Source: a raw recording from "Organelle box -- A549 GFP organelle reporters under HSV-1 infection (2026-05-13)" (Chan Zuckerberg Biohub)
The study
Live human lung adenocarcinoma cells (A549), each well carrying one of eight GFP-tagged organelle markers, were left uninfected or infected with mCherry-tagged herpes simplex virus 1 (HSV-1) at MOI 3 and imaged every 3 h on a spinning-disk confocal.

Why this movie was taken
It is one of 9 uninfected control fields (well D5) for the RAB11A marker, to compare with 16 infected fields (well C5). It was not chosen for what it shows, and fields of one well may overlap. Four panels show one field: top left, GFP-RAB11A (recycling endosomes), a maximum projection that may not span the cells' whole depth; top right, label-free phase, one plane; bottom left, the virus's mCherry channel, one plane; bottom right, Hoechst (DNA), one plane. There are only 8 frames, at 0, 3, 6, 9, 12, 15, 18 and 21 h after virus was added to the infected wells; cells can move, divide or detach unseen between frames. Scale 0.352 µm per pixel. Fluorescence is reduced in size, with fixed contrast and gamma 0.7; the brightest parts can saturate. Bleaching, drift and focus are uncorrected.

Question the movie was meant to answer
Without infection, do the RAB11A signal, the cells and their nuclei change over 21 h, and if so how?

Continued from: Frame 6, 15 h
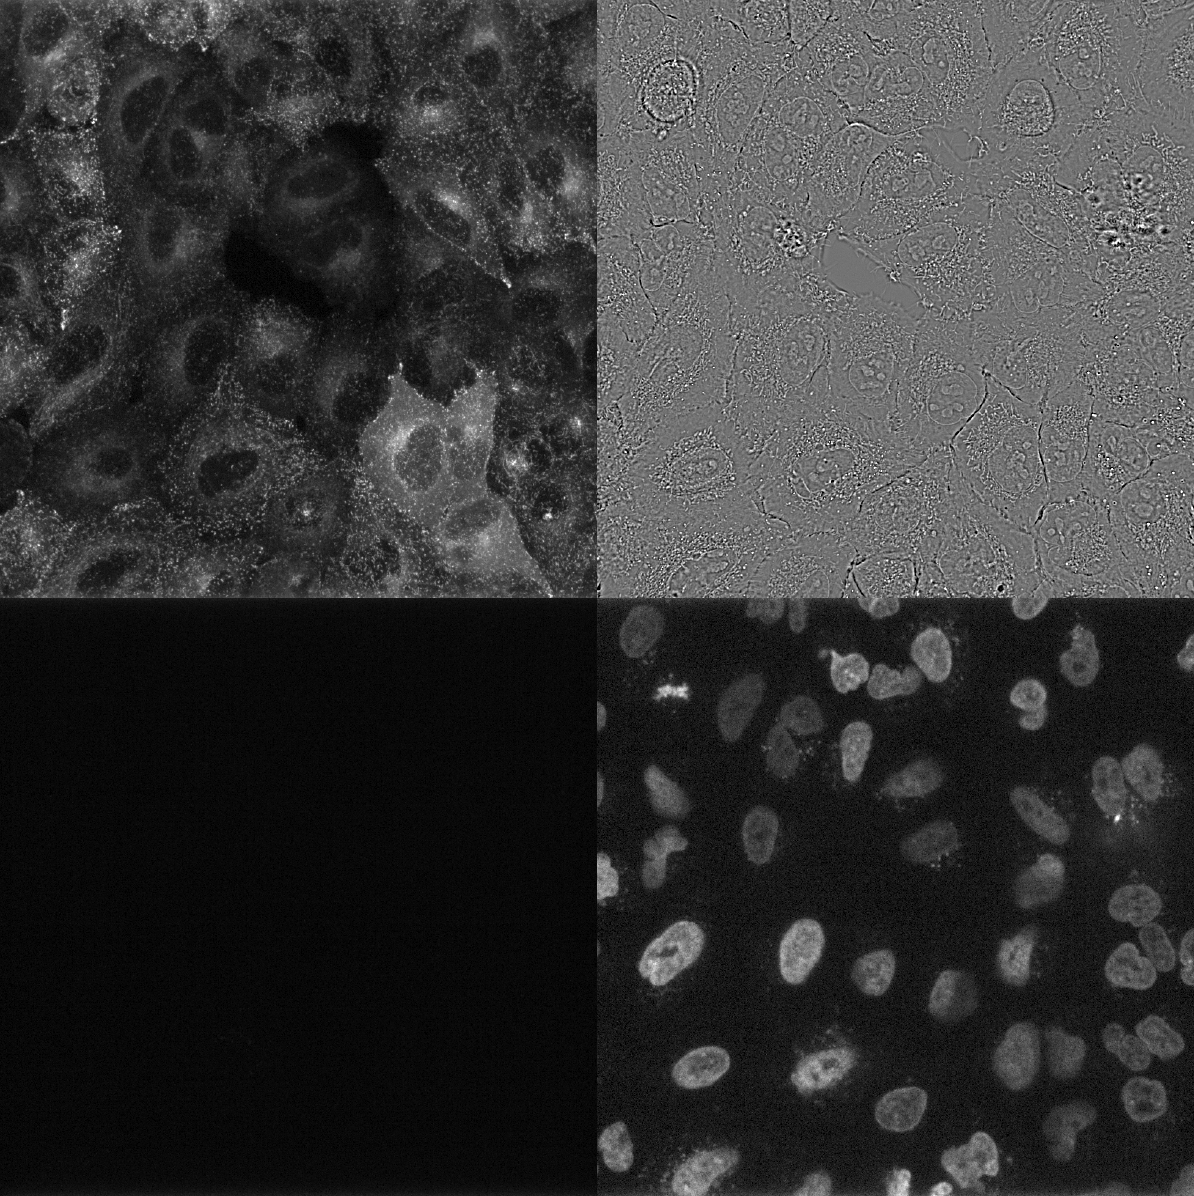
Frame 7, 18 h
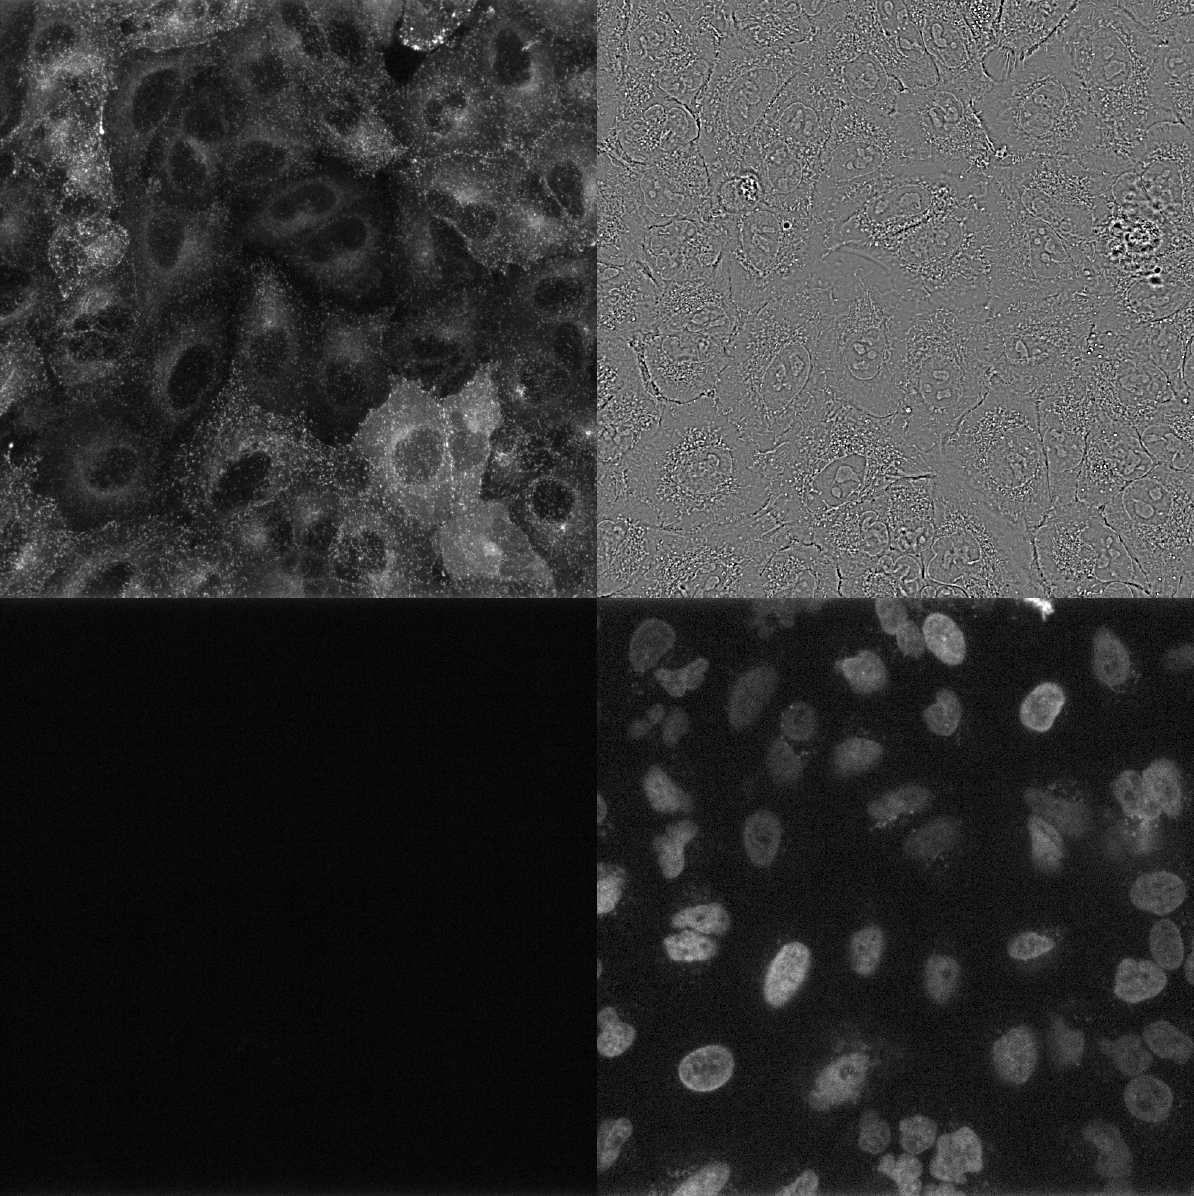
The uninfected cells keep dividing and have now closed the central gap. The metaphase plate near the top left has given way to two irregular, dim nuclei, one split into several lobes, so its chromosomes probably separated. The fragmentation may reflect mis-segregation or uneven nuclear re-formation, but the mother's nucleus was already notched at 12 h, so an irregular shape may simply recur. Lower on the left, a large nucleus is replaced by two closely apposed ones, and near the bottom another is replaced by two smaller ones, probably unseen mitoses. At the top edge, a cell rounds up around condensed chromatin, leaving retraction fibres and a small new opening, most likely another mitosis. Its brighter RAB11A may partly reflect its greater thickness in projection.

Over the former gap, the cell below has spread a thin, RAB11A-poor lamella, with a juxtanuclear RAB11A cluster on its leading side, suggesting polarised recycling.

The dead cell's remains form a compact mass above a faint Hoechst haze, probably lying on top of its neighbours. Puncta persist across the sheet.

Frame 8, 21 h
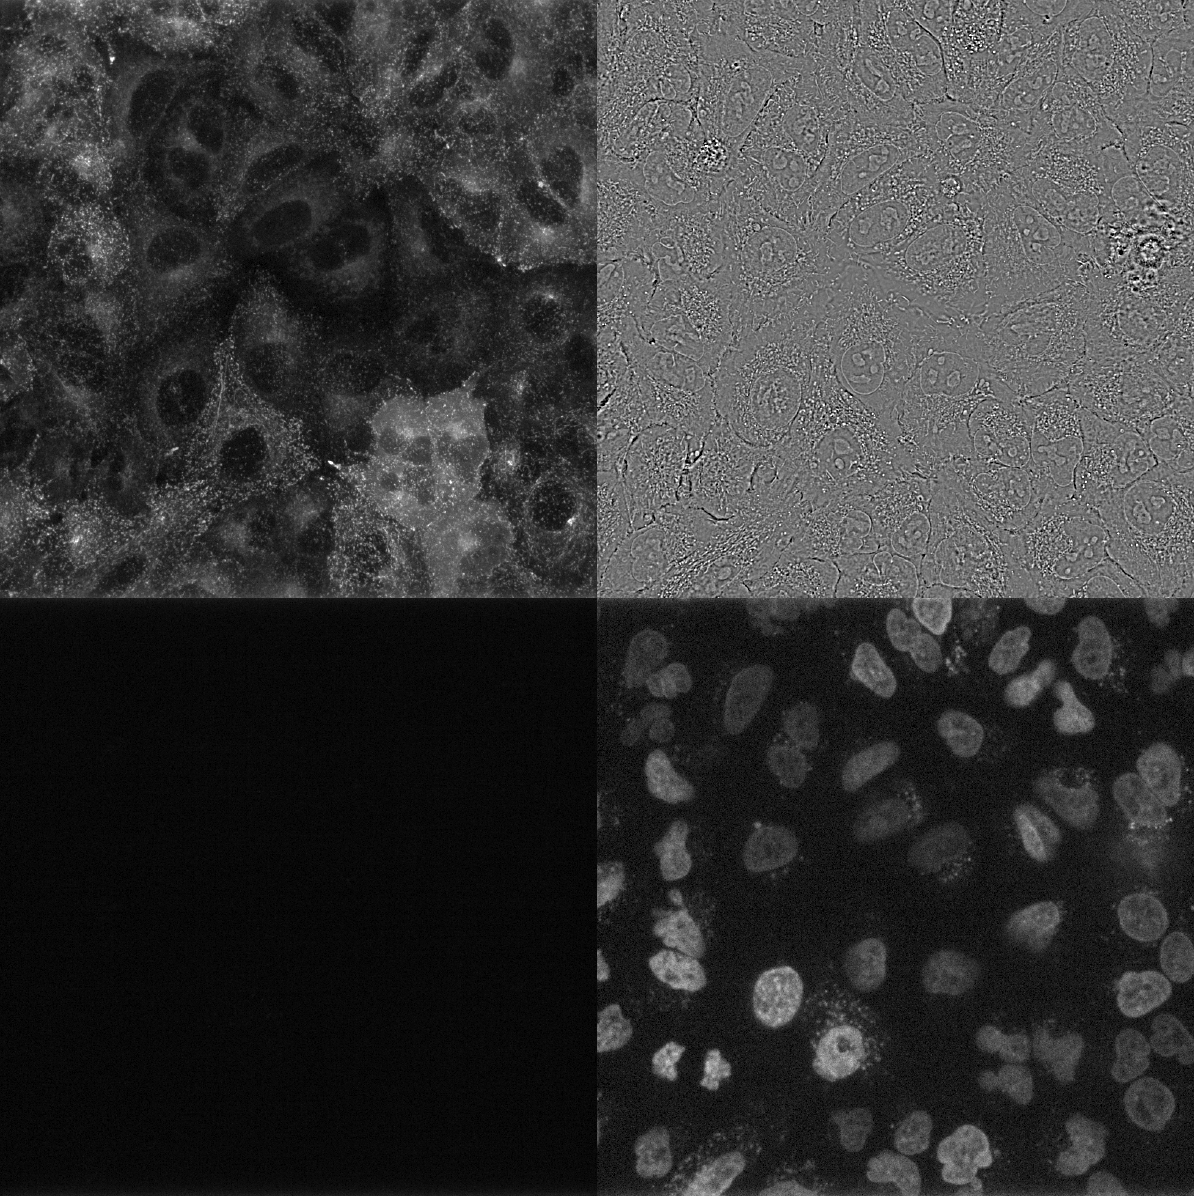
The uninfected sheet ends the series still dividing, now almost confluent. On the lower left, a large oval nucleus has given way to two small, bright, crumpled ones facing each other, most likely daughters just out of mitosis. Among the strongly RAB11A-labelled cells, another nucleus is replaced by two lobed ones, making four bright cells where there were two at 12 h, and one bright nucleus at upper right is replaced by a pair, probably two more unseen divisions. The top-edge cell has lost its condensed chromatin and its opening has closed, supporting mitosis. The top-left lobed nuclei remain lobed, which argues against slow re-formation; mis-segregation or the notched shape already present in their mother could explain it.

RAB11A still forms puncta and juxtanuclear clusters, though cells differ widely; one punctate cell has narrowed, with RAB11A along its slender upper extension. Hoechst specks beside nuclei are clearer, probably partly focus.

The dead cell's remains persist. Over 21 h, this field shows proliferation, gap closure and one evident death, with no mCherry signal. RAB11A keeps its layout, with puncta per cell-covered area down only about a tenth, but its signal in cells falls by about a quarter and its brightest clusters lose over a third of their contrast. That gradual decline could come from bleaching, thinner projection as cells spread, or less membrane in the clusters.

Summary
RAB11A labels recycling endosomes, which return internalised membrane and receptors to the cell surface. In this uninfected A549 sheet, cells kept this compartment as peripheral puncta and, in many cells, a juxtanuclear cluster, while they migrated, divided and packed together. Ruffled, RAB11A-poor fronts pushed into the gaps from 3 h, sometimes reversing (6 h). Closure was uneven: open area halved by 3 h, held until 6 h, stalled again at 12–15 h, and the central gap closed by 18 h.

Division supplied many of the cells: nuclei rose from about 45 to about 60 by eye, although migration into the field may contribute. Most divisions are inferred from one nucleus becoming two. The clearest is the metaphase plate at 15 h, in a rounded cell whose RAB11A was dispersed into puncta. A vacuole-filled cell already abnormal at 0 h flattened by 6 h and was dead by 12 h, with condensed DNA balls, probably by apoptosis. Its remains persisted to 21 h, apparently above the sheet. Separately, a RAB11A-bearing territory with no visible nucleus collapsed into a granular mass at 9 h.

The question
Partly answered. Cells and nuclei clearly changed: the sheet closed its gaps (compare 0, 12 and 21 h), nuclei multiplied and crowded, and one cell died (12 h). RAB11A kept its layout, with puncta per cell-covered area down only about 10%. Its signal did drift: mean intensity in cells fell about 25%, and the brightest clusters lost nearly 40% of their contrast, gradually and without recovery. Three other uninfected fields of the same well behaved alike (mean down 23–29%, clusters 32–34% in two and 38% in the third). In two infected fields the mean fell more, about 40%, while the brightest clusters did not weaken. Bleaching, cell spreading and focus could explain the control decline, so it is not proof that cells lost recycling membrane, but it is the baseline any infected field must be compared with. The mCherry channel stayed empty. One control well, whose fields may overlap, cannot set the full normal range.

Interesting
1. RAB11A level seems to pass to daughters. The dim, diffuse cell at 0 h apparently produced two cells still dim at 21 h, while two strongly labelled cells became three by 15 h and four by 21 h, all bright. This may reflect stable differences in transgene expression. Moderately sure, as lineage is inferred. Test: track at 5–10 min intervals, or sort dim and bright cells and re-measure.

2. Abnormal nuclei may persist or arise through division. The metaphase cell at 15 h was followed by lobed nuclei still lobed at 21 h, but its own nucleus was already notched at 9 and 12 h, and the cell that died had a multilobed nucleus from the start. Mis-segregation, inherent to this line or provoked by Hoechst and light, or a recurring nuclear shape could contribute. Low confidence in cause. Test: image H2B-labelled cells at short intervals, varying dye and light dose.

3. Hoechst specks surround some nuclei, strikingly in a RAB11A-punctate cell at 15 and 21 h, but also in the dim sisters, so they do not simply follow RAB11A. They also appeared in the collapsed nucleus-free fragment at 9 h, so they can lie in cytoplasm with no nucleus visible. They could be mitochondrial DNA or lysosomal dye; their presence is fairly certain, their identity is not. Test: co-label TFAM and LAMP1 or anti-DNA, with z-stacks.

